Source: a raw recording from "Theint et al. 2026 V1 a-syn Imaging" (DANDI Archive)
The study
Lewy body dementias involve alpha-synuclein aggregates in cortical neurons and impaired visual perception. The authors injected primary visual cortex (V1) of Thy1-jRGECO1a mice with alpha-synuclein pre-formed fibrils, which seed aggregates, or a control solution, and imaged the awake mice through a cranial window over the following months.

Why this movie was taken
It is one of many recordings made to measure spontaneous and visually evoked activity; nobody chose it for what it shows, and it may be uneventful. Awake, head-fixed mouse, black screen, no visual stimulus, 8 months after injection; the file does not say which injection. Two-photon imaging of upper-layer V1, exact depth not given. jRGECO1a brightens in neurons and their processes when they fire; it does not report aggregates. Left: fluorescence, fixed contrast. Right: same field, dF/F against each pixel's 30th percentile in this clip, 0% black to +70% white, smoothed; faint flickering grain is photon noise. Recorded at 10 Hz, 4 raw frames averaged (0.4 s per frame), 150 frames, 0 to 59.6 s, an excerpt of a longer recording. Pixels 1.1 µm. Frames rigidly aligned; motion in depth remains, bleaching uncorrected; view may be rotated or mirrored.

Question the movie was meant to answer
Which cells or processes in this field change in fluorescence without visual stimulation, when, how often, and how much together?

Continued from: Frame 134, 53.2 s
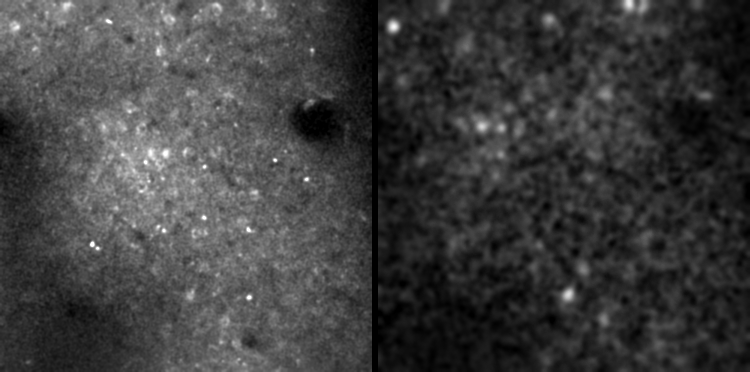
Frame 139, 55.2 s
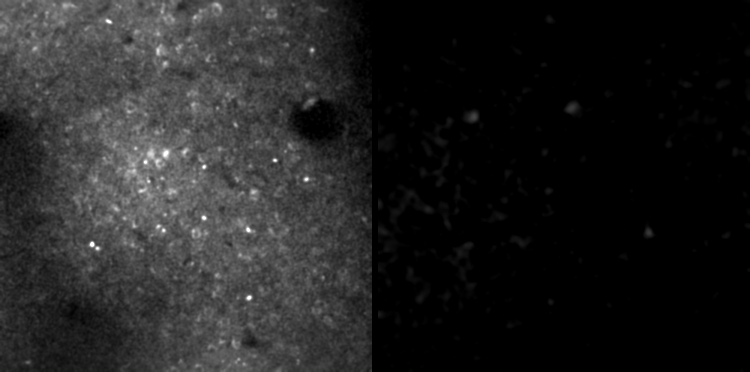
The shared activation continues for about two seconds as individual neurons take turns, and the network then drops into another near-blank trough. Most leaders at 53.2 s have faded by 53.6 s, but the far-side soma stays bright until 54.0 s, probably through repeated spiking. Its close neighbour strengthens at 54.0 s, and both are lost or weak by 54.4 s.

Neuropil dips only partly at 53.6 s and peaks again at 54.4 s, when an edge neuron fires a strong burst, vivid in raw fluorescence too, though not as strong as its own burst near 46 s. It is much dimmer at 54.8 s and only a trace at 55.2 s, as expected when calcium entry stops and clearance follows. Two neurons flanking the area above the central cluster flare together at 54.8 s. They remain weakly raised at 55.2 s, while nearly all neuropil falls below baseline.

This is the largest one-frame fall of the neuropil so far, from about 11% above baseline to 6% below. It still fits rapid clearance after input stops, because the puncta and central rings look the same on both sides of the fall. Rings merely stand out more once the neuropil around them has dimmed.

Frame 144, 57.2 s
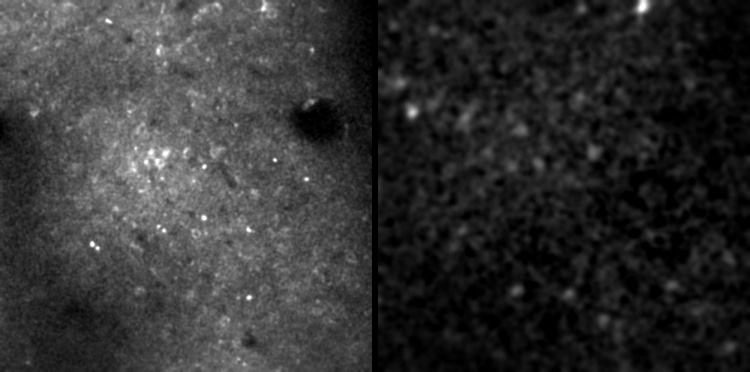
The network falls fully quiet, then returns to a shared activation in two steps, with one edge neuron active throughout the recovery. At 55.6 s both flanking neurons and nearly all neuropil are below baseline. By 56.0 s neuropil rebounds, slightly more toward the vessel side of the field, and the neuron beside the dark area at the opposite edge flares, bright in raw fluorescence too. This is the cell that fired so strongly at 45.2 s. It dims at 56.4 s as neuropil dips, regains its strength at 56.8 s and is somewhat weaker at 57.2 s. Two bursts, each adding calcium, could explain this; the matching dip in the neuropil suggests that shared input also modulates it.

Several neurons above the central cluster rise weakly at 56.4 and 56.8 s, probably through shared input. As neuropil becomes most widespread at 57.2 s, most of them fade or merge into it, while a neuron at another edge flares abruptly, as expected from a strong burst. The puncta and central rings hold steady across these frames, so the rebound is probably real calcium in axons and dendrites.

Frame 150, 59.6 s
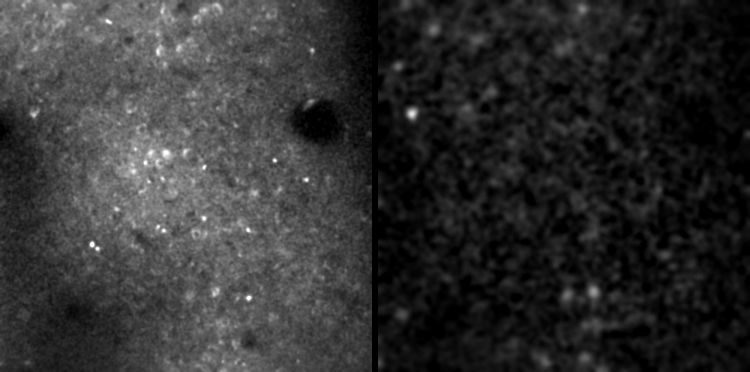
The network passes through one more shared activation between two shallow dips, and the clip ends as activity returns. By 58.0 s both edge neurons active at 57.2 s have almost faded and neuropil has eased, though it stays slightly above baseline. At 58.4 s neuropil rises broadly and a neuron on the far side of the central cluster flares, but only a trace remains by 58.8 s, probably a brief burst. Several other somata then peak together, including one at the edge and a few above the cluster, as different cells answer the same common input.

The neuron beside the dark edge area recovers at 58.4 s, peaks at 58.8 s at one of its strongest levels, stays clearly raised as neuropil dips at 59.2 s and brightens again at 59.6 s, when it is the brightest cell. Repeated bursts fit this course. The image softens briefly at 58.4 s, so movement may affect that frame, but it is clear again from 58.8 s, so the later rise and dip do not depend on blurring.

Two close neighbours begin to rise more weakly at the end. Over this minute, the repeated brief firing of single cells is the most secure observation, and the population swings around it are also probably real.

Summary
In upper-layer V1, recurrent, thalamic and arousal-related inputs can drive neurons without visual stimulation; spikes admit calcium and brighten jRGECO1a. Three somata were already active at 0.0 s. Afterwards, brief bursts passed among changing sets of neurons while neuropil, the mesh of axons and dendrites, rose and fell every few seconds between about 13% below and 17% above a low baseline, with broad rises near 1.2, 6.8, 11–13, 22.8, 27.6, 30.4, 39.2, 44.4, 53.2–54.8 and 58.4 s.

Some neurons fired outside these rises, including one at 48.4–48.8 s when neuropil was lowest. Others peaked in turn within them (36.8–40.0 s), or flared with close neighbours (23.6, 50.8 s). Strong bursts often rose within one frame and typically halved in the next.

Near-blank troughs at 35.2, 42.0–42.4, 47.6–48.8, 52.0–52.4 and 55.2–55.6 s probably reflect withdrawn input. Inert puncta stayed bright and sharp through them, and the indicator in these mice halves within 0.11–0.18 s (PMC6181368), so the falls are not too fast for clearance. Focus did shift at other times: briefly near 22.4 and 40.0 s, and slightly but persistently from about 26.8 to 41.2 s.

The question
Partly. Many somata, a few possible dendrites and the neuropil change without visual stimulation. Most somata flare briefly, but some recur: the edge neuron beside the dark area is active at 12.0, 18.4, 20.4–22.0, 43.6, 44.8–47.2 (its strongest, at 45.2 s), 50.4–50.8, 56.0–57.2 and 58.4–59.6 s. Neuropil moves together across the field (median correlation between parts 0.91), and more somata are bright when it is high. Single cells are only loosely tied: after subtracting the local surround, the median pairwise correlation among 18 of the active cells I followed is near zero (−0.08), and some fire when neuropil is at baseline or below (18.4, 48.8 s). In mouse V1, neuropil is likewise more correlated than cells are (PMC5519560).

Exact rates remain unanswered. Several cells that look active for seconds between 26.8 and 41.2 s are visible mainly while the plane is shifted, and weak firing below baseline is not displayed. One clip of unknown treatment cannot show an alpha-synuclein effect.

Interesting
1. The edge neuron recurs during both high and low neuropil. It may be highly excitable or receive input the wider network does not. Recurrence is fairly secure, since its signal does not follow the focal shift; the cause is a guess. Tracking it across the full recording and sessions, with a calcium-independent marker to correct for depth, would test this.

2. Close neighbours flare together and then diverge: at 50.8–51.2 s one nearly vanishes while the other lingers. Shared input with different spike output could explain this, with moderate confidence, because the puncta show no focal shift between those frames. Faster imaging with paired recordings would separate shared input from chance.

3. Bright puncta persist through troughs while neuronal signals vanish. jRGECO1a accumulates in lysosomes (PMC4846379), including in Thy1-jRGECO1a mice (PMC6181368), so that is their likely nature; lipofuscin is possible. Their stability also makes them a built-in depth marker. Lysosomal and phosphorylated alpha-synuclein staining of the same tissue would identify them and test any link to aggregates.

